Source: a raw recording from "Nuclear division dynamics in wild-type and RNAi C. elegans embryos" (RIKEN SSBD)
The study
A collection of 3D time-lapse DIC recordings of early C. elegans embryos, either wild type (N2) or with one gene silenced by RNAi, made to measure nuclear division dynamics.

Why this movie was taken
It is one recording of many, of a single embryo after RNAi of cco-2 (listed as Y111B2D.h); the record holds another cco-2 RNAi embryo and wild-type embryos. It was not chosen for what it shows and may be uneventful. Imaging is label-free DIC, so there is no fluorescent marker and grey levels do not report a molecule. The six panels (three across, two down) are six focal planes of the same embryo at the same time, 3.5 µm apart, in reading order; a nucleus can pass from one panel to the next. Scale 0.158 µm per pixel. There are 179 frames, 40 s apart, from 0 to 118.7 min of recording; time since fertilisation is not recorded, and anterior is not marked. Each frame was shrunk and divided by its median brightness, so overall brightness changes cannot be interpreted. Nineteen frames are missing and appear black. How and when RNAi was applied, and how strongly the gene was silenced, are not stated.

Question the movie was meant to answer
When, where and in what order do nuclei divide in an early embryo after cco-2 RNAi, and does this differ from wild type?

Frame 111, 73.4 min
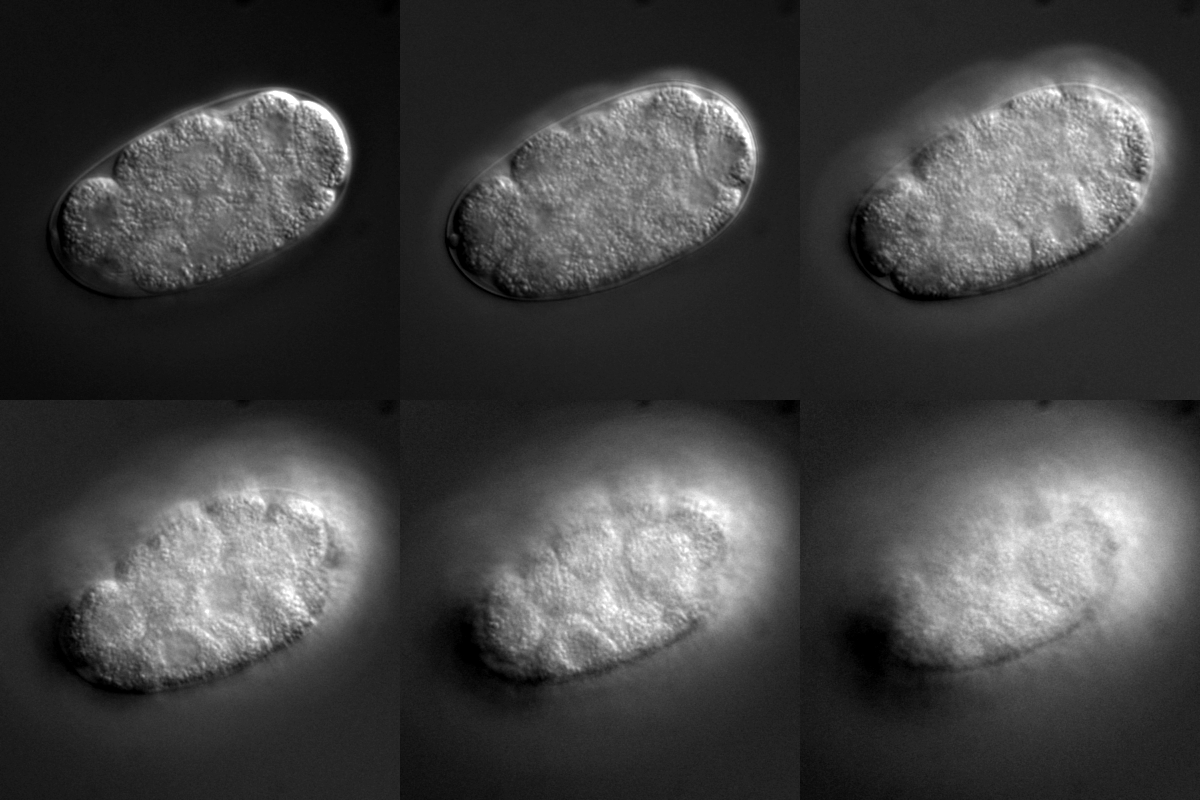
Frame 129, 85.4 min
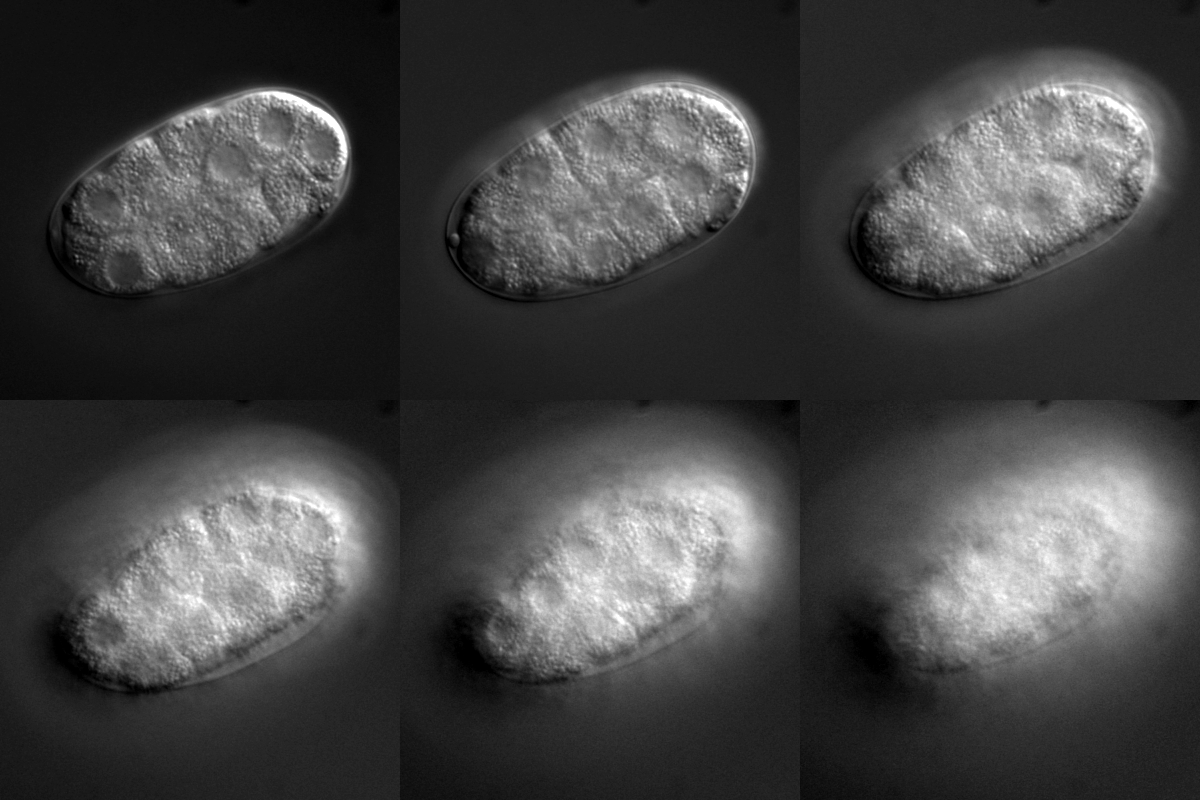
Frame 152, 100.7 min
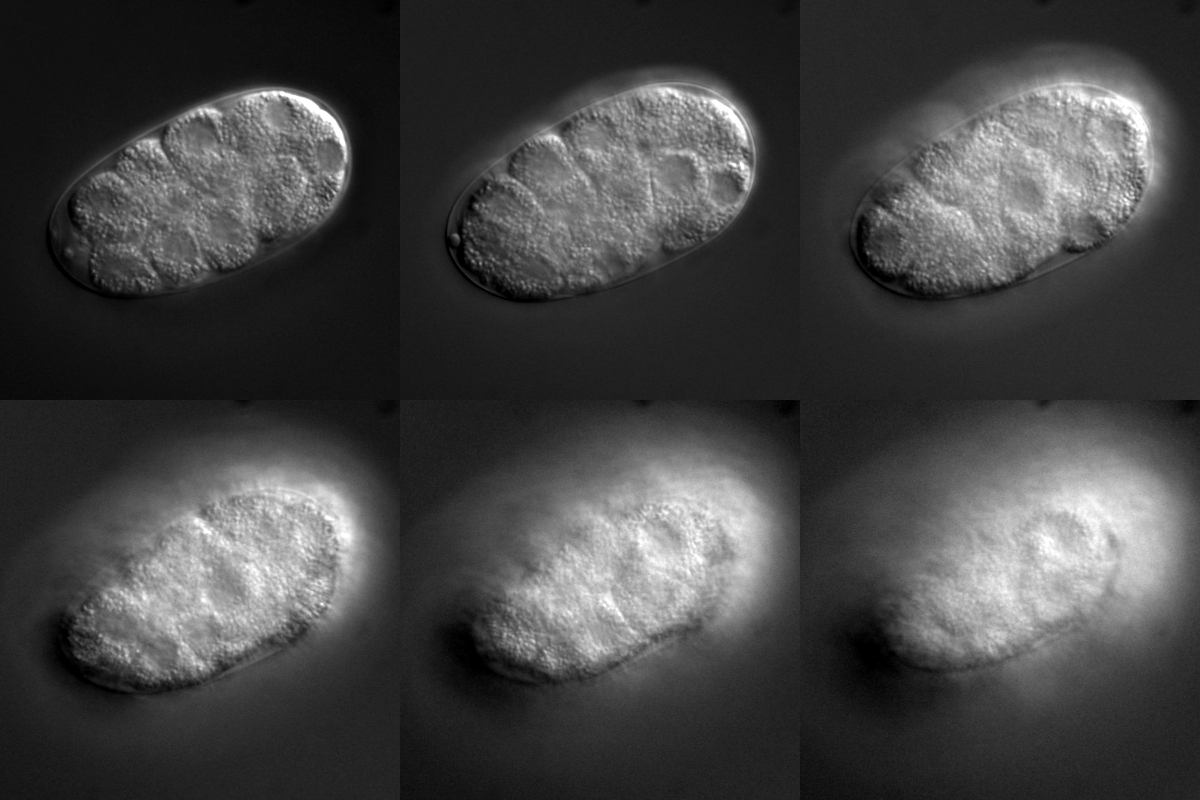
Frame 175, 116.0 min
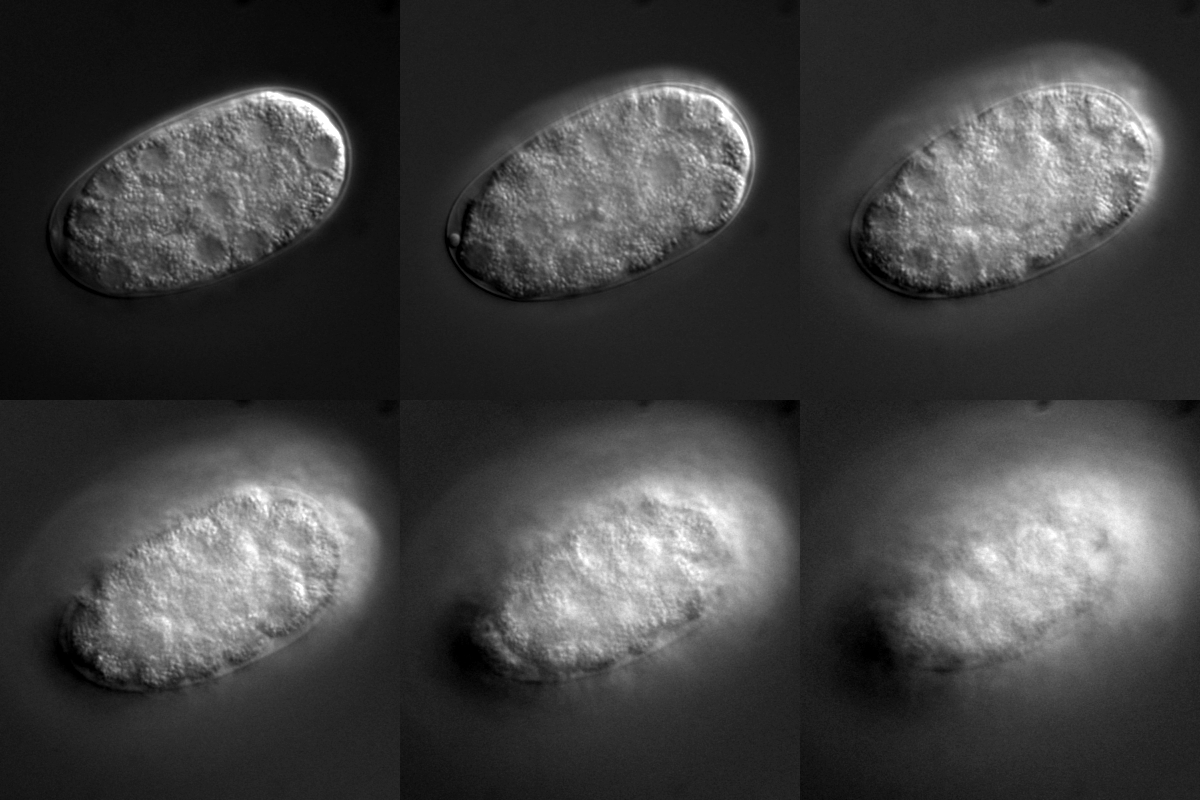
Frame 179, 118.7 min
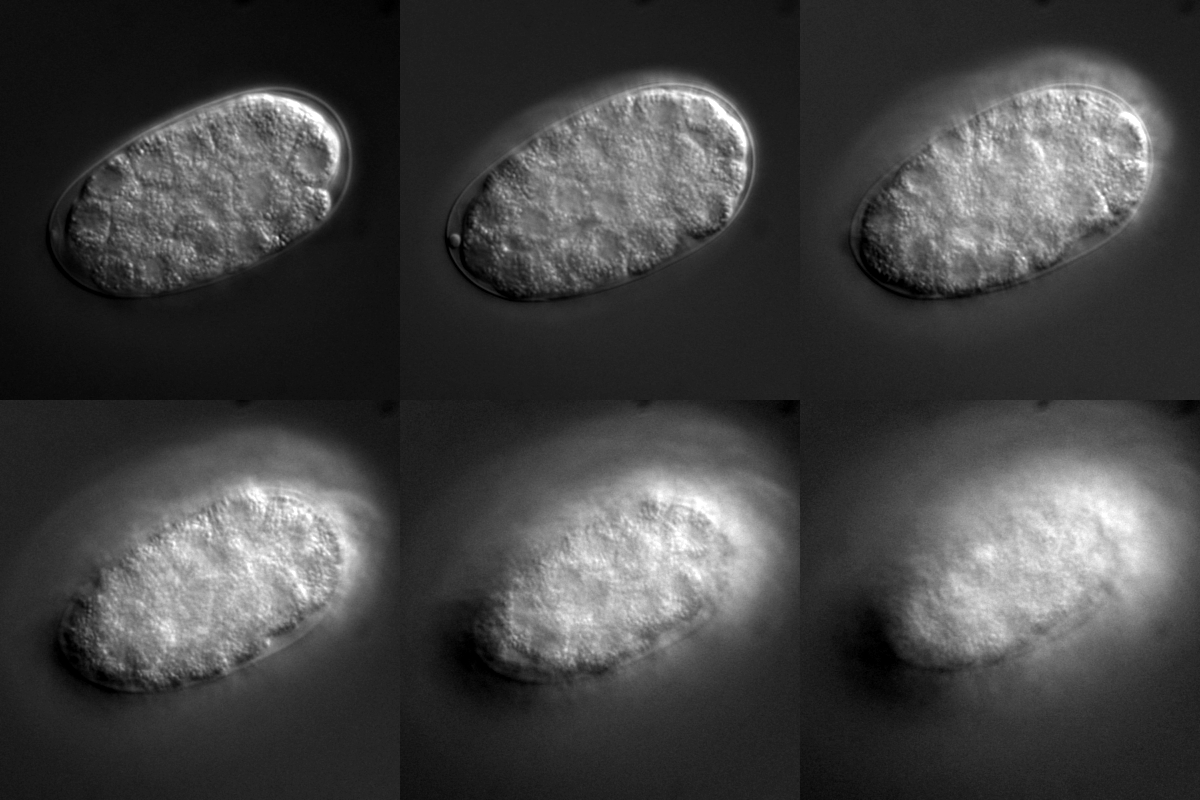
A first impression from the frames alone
The nucleus called Ep may belong to D, so the 7 min 'Ea-Ep spread' may be a difference between lineages. Seen: from about 91 to 116 min the posterior nucleus lies roughly one nuclear diameter from the posterior cortex, while the central nucleus lies near the long axis. The central one is lost by about 110.7 min and the posterior one at about 117.4 min. Established: E's daughters internalise together and usually divide close together, while D sits at the posterior, dorsal to P4. Inference: a nucleus this close to the posterior surface fits D at least as well as Ep. If it is D, its interphase runs from P3's envelope breakdown (about 74.7 min) to about 117 min, and the real Ep has yet to be found, perhaps deeper beside Ea. If it is Ep, a 7 min gap between gut sisters after cco-2 RNAi would be worth explaining. Either outcome changes the notes.

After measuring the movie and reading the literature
Late-dividing posterior nucleus is gut cell Ep, not D
In this one embryo the posterior nucleus traces back to the gut founder cell and so is Ep, not the muscle precursor D; its roughly 6-7 minute lag behind its gut sister is real here, was not seen in the three other embryos that could be scored, and has no tested cause.

Tests missing first: no lineage or gut marker, no knockdown measure, and Ea and Ep in the other movies were named by position without a back-track. Cause is therefore untested.

The question was whether the late nucleus near the posterior end of this cco-2 RNAi embryo is the gut precursor Ep or the muscle precursor D. In this one embryo it is Ep.

The observation holds. A large nucleus lies near the posterior end in plane 2 and another lies centrally. The central one loses its smooth texture at about frame 167-168 (111 min) and the posterior one at about 177 (117.4 min) (images). The film ends two frames later, and a looser track sees a smooth patch again at frame 179, so Ep's daughters were not confirmed; the gap could be longer than 6-7 min but not shorter for that reason.

Tracked backward, the posterior nucleus stays clearly smooth to frame 97 and then enters the posterior product of a division at frames 92-96. The central nucleus goes to the other product; here the images carry the case, as texture is weak at frames 93-103. By position, size and order the mother is E. P3 is a separate cell whose nucleus is visible beside Ep at frames 97-109, and it divides only at about frames 111-116. A nucleus already present then cannot be D. The likely D lies between Ep and the cortex and is still intact at the end, though its automatic track is poor at frames 114-123 and 137-141.

The lag is thus between gut sisters. A gap of 6 min or more appears in 0 of 3 other scored embryos: about one frame or less in two wild types, one of them with Ep first if either, and 2-3.3 min in the second cco-2 embryo. Two wild types could not be scored. This embryo is also slow, so individual slowness is the likelier reading; a cco-2 effect gets about 10%.

Could the data handling create this? Brightness scaling cannot move a nucleus. Planes 3.5 um apart can hide one, but neighbouring planes were read; missing frames f104, f108, f110 and f115 interrupt the early track, while no frame is missing from f154 to the end, where the gap is measured.

The nearest paper opened, PMC4152275, gives the long wild-type E-daughter cycle. What remains new is one unreplicated lag. I could not retrieve the dataset's paper.

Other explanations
Posterior nucleus is D: about 2%; it is present while P3 is still undivided. Track switch between neighbours: about 3%; separate seeds agree, but f104, f108, f110, f115 are black and the best plane changes 2-1-2 at f106-112. Central nucleus not Ea: about 5%; the images favour Ea but the automatic texture is weak at f93-103 and noisy (0.38-0.53) at f128-139. Lag produced by focus: about 5%; adjacent planes were read and nearby nuclei stayed sharp. Given that the lag is real, its cause: individual slow embryo, stress or ordinary variation about 88%; cco-2 effect about 10%, with Ea first in both RNAi embryos but the second showing only 2-3.3 min.

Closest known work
Nearest opened: PMC4152275 (passages): wild-type E daughters have a long, 42 +/- 2 min cycle, 32 min in wee-1.1 mutants. Same cells; the passages give no Ea-Ep gap and no cco-2. Also PMC4501849 (passages): RNAi screen of division asynchrony between sisters, for reduced asynchrony; passages did not show Ea/Ep or cco-2. PMC3583717 (passages): Ea and Ep internalise at the 26-cell stage and are covered by neighbours including Da and P4. PMC10070942 (passages): embryo rates differ up to 1.2-fold. PMC9641140: no relevant passage returned. Left as new: one embryo's 6-7 min Ea-Ep gap, without replication.

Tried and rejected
Automatic forward track of P3 slid onto a ventral neighbour, discarded; D was read backward from f179 instead, with the two poor stretches stated. First Ep track in other6 slid to a plane-1 neighbour, rerun in planes 2-3. In other2 the Ea trace is noisy (0.34-0.48 before loss, 0.42-0.52 after), so its score rests on images. other4 not decisive: Ep rises 0.42 to 0.52 at f131-132, Ea 0.40-0.51 at f134-136 with no clean step. Checks returned no pictures. Not run: back-tracks to E and exact birth frames in other embryos, lineage or gut markers, knockdown level.

